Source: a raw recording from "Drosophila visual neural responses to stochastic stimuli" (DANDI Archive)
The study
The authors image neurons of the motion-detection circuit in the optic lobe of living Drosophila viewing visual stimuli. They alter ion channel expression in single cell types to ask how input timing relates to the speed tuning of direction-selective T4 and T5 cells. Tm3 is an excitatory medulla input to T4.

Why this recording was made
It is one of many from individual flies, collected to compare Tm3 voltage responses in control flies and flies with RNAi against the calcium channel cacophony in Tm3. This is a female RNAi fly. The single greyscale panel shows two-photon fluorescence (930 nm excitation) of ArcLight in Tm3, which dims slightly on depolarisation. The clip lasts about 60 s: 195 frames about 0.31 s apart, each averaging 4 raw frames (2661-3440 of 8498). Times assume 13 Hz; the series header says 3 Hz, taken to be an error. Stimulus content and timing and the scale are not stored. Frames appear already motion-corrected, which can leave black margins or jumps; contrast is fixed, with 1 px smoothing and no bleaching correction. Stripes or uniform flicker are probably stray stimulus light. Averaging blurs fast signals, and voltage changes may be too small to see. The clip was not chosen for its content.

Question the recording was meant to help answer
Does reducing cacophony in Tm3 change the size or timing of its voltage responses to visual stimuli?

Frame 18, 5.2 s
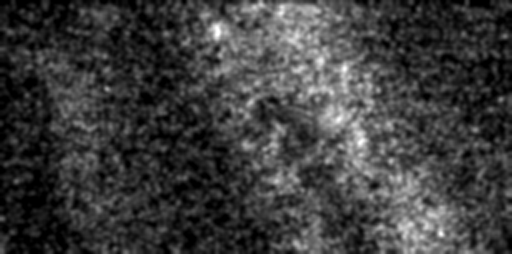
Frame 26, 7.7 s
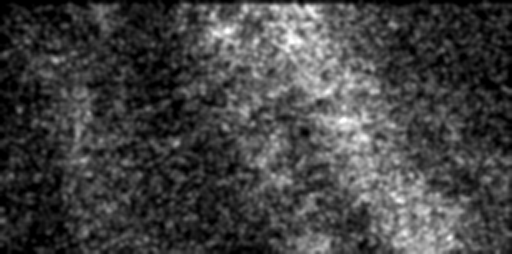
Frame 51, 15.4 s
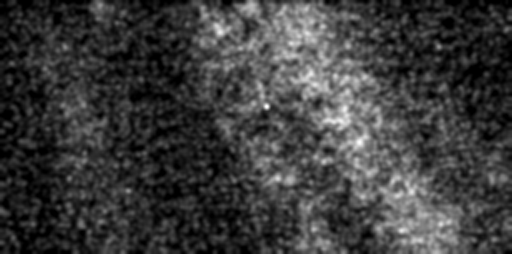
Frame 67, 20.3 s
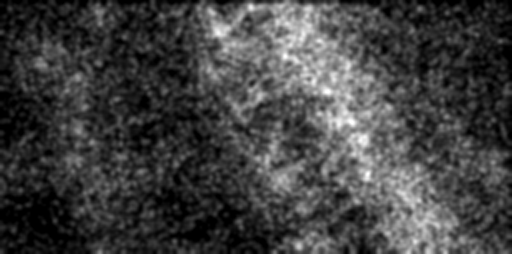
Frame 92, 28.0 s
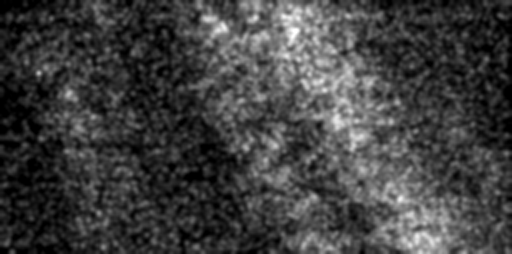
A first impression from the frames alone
Tm3 depolarises when flicker stops and sits more hyperpolarised during flicker. Seen: the band dims six times about 10 s apart (near 5, 15, 25, 35, 45 and 55.7 s), each time within a frame or two of the stray light settling, while unlabelled areas keep about the same mean. Known: ArcLight dims on depolarisation, and Tm3 is an ON cell driven by brightness increments. Inference: a mean shift toward hyperpolarisation during flicker, with depolarisation at its end, is not the obvious prediction for an ON cell. It could mean asymmetric rectification (dark phases inhibit more than bright phases excite), inhibition recruited by flicker followed by rebound, or a step to a brighter steady screen. A slow pH effect on the sensor could add to it. The link to the stimulus is inferred because the stimulus was not stored.

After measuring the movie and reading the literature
Tm3 voltage sensor dims when flicker stops
In this fly, at all six flicker ends seen, a voltage sensor in Tm3 visual cells dimmed by about a tenth although stray light hints that average screen brightness barely changed; one of five other flies clearly showed the same, and the cause is untested.

What could not be tested comes first: there is no stimulus record, no voltage-insensitive sensor and no pharmacology, so cause and mechanism are open.

Tm3 is a medulla cell that depolarises to light and feeds the ON motion detector T4; ArcLight dims on depolarisation. In this fly with reduced cacophony in Tm3, the first reader saw dimming about every 10 s as stray flicker stopped. It is there. Flicker times taken only from row stripes in unlabelled tissue give a 10.15 s cycle, and labelled tissue falls by 8-15% at 6 of 6 ends. It is 6.5% brighter in flicker, in 6 of 6 cycles (p=0.001). The change scales with label, includes the adjacent inner arbors, and survives checks of focus and movement. Frame averaging, smoothing and stored motion correction would not create a 10 s cycle limited to label, though averaging hides fast responses.

A brighter steady screen is the ordinary explanation. Main-movie stray light argues against it: background differs by about 0.4-0.8 units, flicker if anything brighter; the within-flicker slope predicts a 0.16% dimming, while 6.8% brightening is measured; light-matched frames still differ. This needs detector leak to follow what the eye sees, which is untested. In the one repeating fly, background is brighter in flicker, by an amount that shrinks in darker pixels as leaked label would; light there is not settled.

The best reading is a mean voltage change, about 50%: Tm3 more hyperpolarised in flicker, with a partly transient depolarisation at its end. This form suits a band-pass ON cell. Photoreceptor compression is the plainest mechanism; recruited inhibition or rectification would look the same. A slow sensor or intrinsic effect could contribute. Support for the ON sign is weak: r=-0.45 within flicker against -0.22 in steady frames, nothing at later lags, and r=+0.10 in the repeating fly.

Repeats count against a general claim. Of five other movies, one RNAi fly repeats it (+6.6%), one RNAi fly has a 10.1 s cycle without net shift, two controls show nothing though a 2% wave would be detected, and one control is spoiled by movement. Two of three RNAi flies against none of two controls is a lead only, since sessions and light leak differ.

The source paper could not be opened; its record does not mention the effect. The nearest paper opened, PMC8891015, gives Tm3's ON sign under binary noise. Left as new is the mean shift at flicker start and end, in two flies. Stored stimulus timing, full-rate averaging and a voltage-insensitive sensor in both genotypes under one protocol would decide it.

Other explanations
1. Compressive front end (inside the 50%, about 25%): flicker of equal linear mean is effectively dimmer after photoreceptor compression, so its end is an effective ON step. Fits sign, transient and light-matched result; the most ordinary voltage account. Not testable here.
2. Inhibition recruited by flicker, or asymmetric rectification in Tm3 (inside the 50%, about 20%; other voltage mechanisms take the rest). Fits equally; needs pharmacology or contrast variation, not testable here.
3. Slow non-voltage sensor effect (pH, intrinsic signal), about 22%. For: recovery over seconds; a late slow intrinsic signal occurs with ArcLight in mouse bulb (PMC4429559). Against as the whole account: the fall takes 1-2 frames. Needs a voltage-insensitive sensor.
4. Steady screen truly brighter (ordinary ON response), about 18%. Against: main-movie stray light differs by only 0.4-0.8 of about 30-39 units, flicker if anything brighter. For: detector and eye may see different light; rec_15982455 cannot be used as a light meter.
5. Movement or focus, about 5%. Against: sharpness and shift regression. It does explain control rec_15982307.
6. Stray light added to the band, about 5%. Against: the change scales with label, and background hardly moves.

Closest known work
Nearest opened: PMC8891015 (passages). Whole-cell Tm3 recordings under 60 Hz binary white noise; voltage correlates positively with luminance. Same cell and stimulus type. Left as new: a mean shift at flicker start and end; the passages read show none, and slow drifts were subtracted there.
PMC7069908 (opened, passages): review listing Tm3 as a band-pass ON cell with a decaying step response. Same transient form; no flicker-to-steady change.
PMC2628724 (opened, passages): photoreceptors and lamina cells adapt to stimulus statistics within seconds. Same time scale, other cells.
PMC8371135 (opened, passages): rectification and baseline in T5 inputs by calcium imaging; other cells and sensor.
PMC4429559 (opened, passages): slow intrinsic signal with ArcLight in mouse bulb; supports rival 3.
PMC7655108 (opened, passages): ion channel location in T4/T5; no Tm3 voltage effect in the passages read.
PMC13211874 (opened): nothing matched Tm3, ArcLight or voltage.
Searches did not return direct reports on Tm3 voltage kernels or T4/T5 contrast adaptation that I know of from memory; these remain unread leads.

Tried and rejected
- Bleaching, drift, saturation: no matching trend.
- Movement, focus: shifts regressed out, sharpness compared; effect remains.
- Additive stray light: background mean, spatial slope, light-matched frames, darkest pixels.
- Clipping: 5.7% of dark pixels in flicker, 4.7% in steady periods; too little to hide a large light step.
- Control sensitivity: injected 2, 4 and 6.5% waves are recovered in both usable controls, but a 6.5% wave gives only p=0.12 in rec_15982977, so that fly's null is weak.
- Raw-data handling: averaging four raw frames hides fast responses and mixes bright and dark phases, but cannot make a 10 s cycle confined to label; stored motion correction and smoothing likewise; the 60 s excerpt gives six cycles only, and the full session was not seen (inference).
- Genotype effect: not concluded.

